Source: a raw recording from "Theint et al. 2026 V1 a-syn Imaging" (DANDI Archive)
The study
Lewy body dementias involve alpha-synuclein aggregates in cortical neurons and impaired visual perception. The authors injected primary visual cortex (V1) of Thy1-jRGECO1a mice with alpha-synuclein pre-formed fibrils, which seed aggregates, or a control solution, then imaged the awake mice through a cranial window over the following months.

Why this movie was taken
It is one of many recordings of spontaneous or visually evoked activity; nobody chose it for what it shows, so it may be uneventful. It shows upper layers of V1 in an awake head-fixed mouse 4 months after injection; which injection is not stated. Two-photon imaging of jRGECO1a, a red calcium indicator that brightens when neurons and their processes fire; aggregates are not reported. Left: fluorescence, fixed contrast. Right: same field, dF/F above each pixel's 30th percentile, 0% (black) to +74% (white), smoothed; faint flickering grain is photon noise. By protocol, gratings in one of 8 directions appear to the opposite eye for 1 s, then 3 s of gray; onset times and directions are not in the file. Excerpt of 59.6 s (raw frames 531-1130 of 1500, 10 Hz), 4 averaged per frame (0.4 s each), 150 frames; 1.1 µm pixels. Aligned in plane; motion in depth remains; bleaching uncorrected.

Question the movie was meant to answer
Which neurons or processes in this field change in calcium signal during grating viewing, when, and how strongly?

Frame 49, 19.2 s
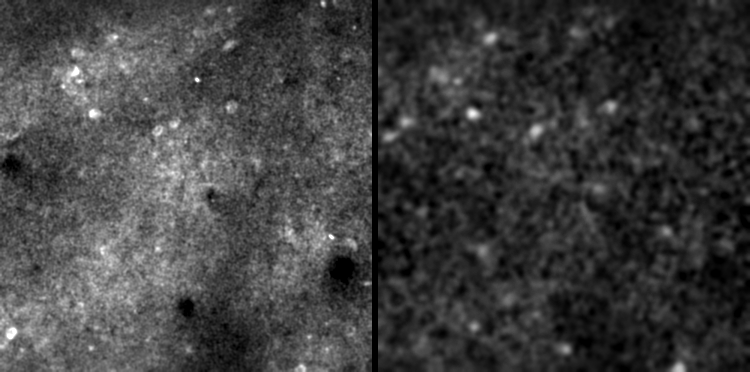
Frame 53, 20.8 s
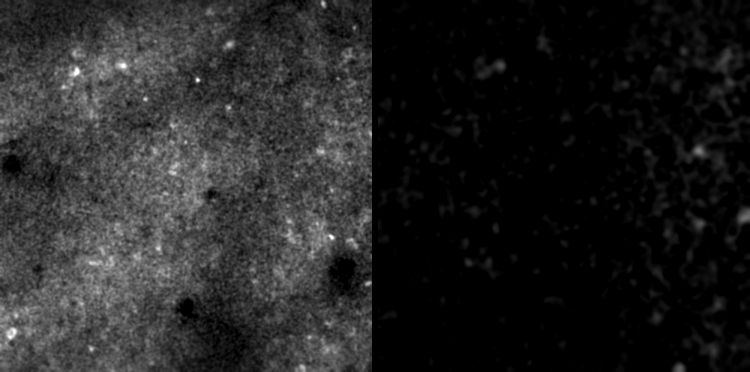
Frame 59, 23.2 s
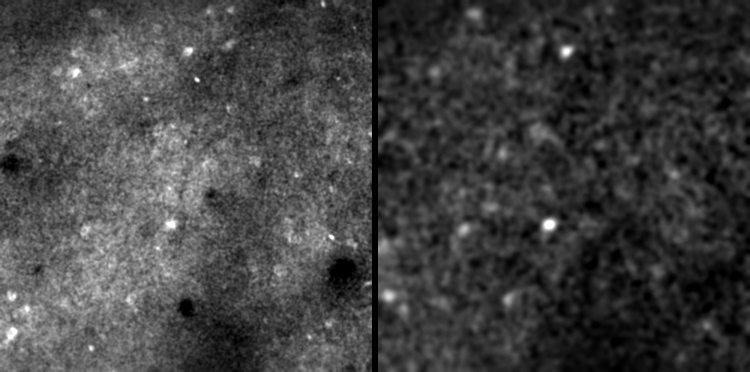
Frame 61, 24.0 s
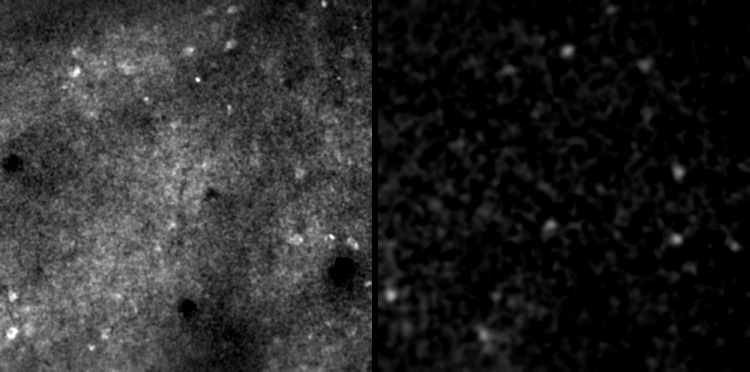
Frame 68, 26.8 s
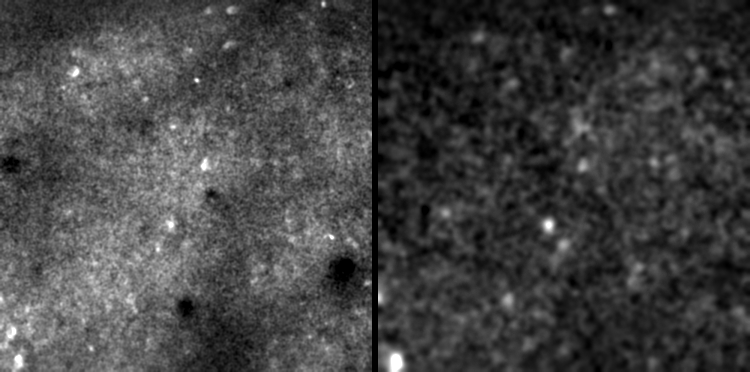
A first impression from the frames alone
Specific multi-cell ensembles, not just one neuron, return after 32 s. The 15.2 s and 47.6 s beats share the strong upper-left neuron, the upper soma between the vessels and a source above-left of the central vessel. The 19.2 s and 51.2 s beats share the same upper-left neuron, a left-edge elongated source, the lower soma between the vessels and a source above-left of the central vessel. The left-of-centre neuron is also raised at 3.2 s and again near 35 s, and at 6.8 s and 38.8 s the neuropil is raised in the same upper-left region. A 32 s round is what eight directions at 4 s in fixed order would give. Partial ensemble recurrence is harder to explain by generic arousal than a single repeated cell. Some members are weak, and they were picked by eye after the fact.

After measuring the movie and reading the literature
Same cell groups fire again every 32 seconds
In a mouse watching moving stripes, partly the same groups of visual-cortex cells light up again 32 seconds later, most simply because eight stripe directions, 4 seconds apart, are shown in a repeating order.

The cause cannot be tested directly: the file has no stimulus times or directions, and this clip covers fewer than two full rounds. What can be tested is whether groups of cells return after 32 s, and they do.

The first reader saw, by eye, cells bright at 15.2 and 19.2 s brighten again at 47.6 and 51.2 s. I detected 200 candidate cells blind to the claim. The most similar non-neighbouring moments are exactly 80 frames, 32 s, apart. Seven of seven early beats find their best non-adjacent match eight beats later; backward it is five of seven. An exact test corrected for choice of phase gives p = 0.0002, and an unselected grid of squares gives p = 0.0004.

The recurrence is broad but partial. It survives dropping the strongest cells, removing the reader's own members and splitting the field. Yet correlations are small, no single cell passes multiple-testing correction, most active cells do not repeat, and only five of seven pairs share two or more clearly active cells. Some details of the note fail: the lower soma is barely active at 19.2 s, the left-of-centre cell peaks at 31.2 s, and the 6.8/38.8 s neuropil likeness is not distinctive.

Generic arousal would make all multiples of 4 s alike; they are not. Motion is small and background structure hardly repeats, though removing nuisance signals lowers the correlation from 0.145 to 0.046. Averaging, alignment and excerpting contain no 32-s term, and the same analysis finds nothing in two of two black-screen clips.

Two of three other grating clips clearly repeat it, one from another mouse (969) and one from this mouse; the third, mouse 698, is borderline and not separable from controls on the grid. In 969 extra peaks at three and five beats, and here a cell firing every fourth beat, would fit opposite directions of one orientation; that is inference.

The best account is ordinary: tuned visual-cortex neurons answering gratings shown in a repeating order. The order is inferred; the source preprint could not be opened. The nearest paper I opened, PMC11015011, already shows stimulus-specific recurring ensembles in awake mouse V1, and PMC6181368 shows direction-tuned responses with this indicator. What is left is technical: the stimulus cycle may be recoverable from recordings without logged times. Two repeats cannot separate coupled assemblies from independently tuned cells, and injection identity is unknown, so nothing follows about synuclein.

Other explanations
(1) Arousal or an unselective visual on-response as sole cause: predicts equal similarity at every multiple of 4 s; contradicted by 8 beats alone standing out. A 4-s brightness rhythm does coexist (autocorrelation 0.28 at 4 s). Probability 0.01. (2) Depth or in-plane motion repeating at 32 s: shift at most 0.4 px, background r 0.004; the effect survives regression but falls to 0.046, and only 3 pairs remain if poorer-focus beats are dropped. Probability 0.02. (3) Chance or selection by eye: blind ROIs, unselected grid and phase correction give p 0.0002-0.0004. Probability under 0.01. (4) Internal 32-s rhythm unrelated to stimuli: not seen in 2 of 2 spontaneous clips, which are other sessions. Probability 0.02. (5) A random order that happened to repeat: unlikely, as all seven beats match in sequence. Probability 0.01. (6) Coupled assemblies beyond shared tuning: compatible with the main account, untestable with two repeats.

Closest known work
Nearest, PMC11015011 (opened): awake mouse V1 layer 2/3, 8 drifting directions; unsupervised ensembles recur with particular stimuli and outperform single cells. Same: multi-cell patterns return with the stimulus. Differs: random order with known times, at least 6 repeats; here the red indicator and an order inferred from recurrence. What is left as new: only that the unlogged stimulus cycle can be read from this recording, a technical point. PMC6181368 (opened): Thy1-jRGECO1a V1 cells tuned to 8 directions, single trials and 5-trial averages; anaesthetised, single-cell. PMC8376248 (opened): stable evoked V1 ensembles; under 50% of neurons active again in a later session. PMC8397766 (abstract only): grating responses stable across sessions. PMC8643497 (opened for visual terms only): synuclein cortical imaging; those terms hit only its references.

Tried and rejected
Processing as the source: averaging 4 raw frames spreads signal over at most neighbouring frames, and this analysis used the left (fluorescence) panel rather than the displayed dF/F; rigid alignment to a mean, a per-pixel baseline and fixed contrast contain no 32-s term (inference), and the same pipeline on the spontaneous clips gives no effect. Excerpting limits the test to two rounds (7 pairs) but cannot create a match. A 41-frame detrend was rejected because it made lag 8 look significant in a spontaneous clip (p 0.0005); those p values are not used. Uncorrected label permutation at the brightest phase was negative in rec_16235750 and 698 (p 0.12, 0.29). Uncorrected scans over phase reached p 0.044 in one spontaneous clip, so they were replaced by the phase-corrected test; averaging over phases on the grid gives p 0.030 in the 308 spontaneous clip, so that version is not relied on. Neuropil lag 80 ranks 1 in 698 and rec_16235750, 2 here, 13 in 969: not used. Single-cell recurrence fails FDR.

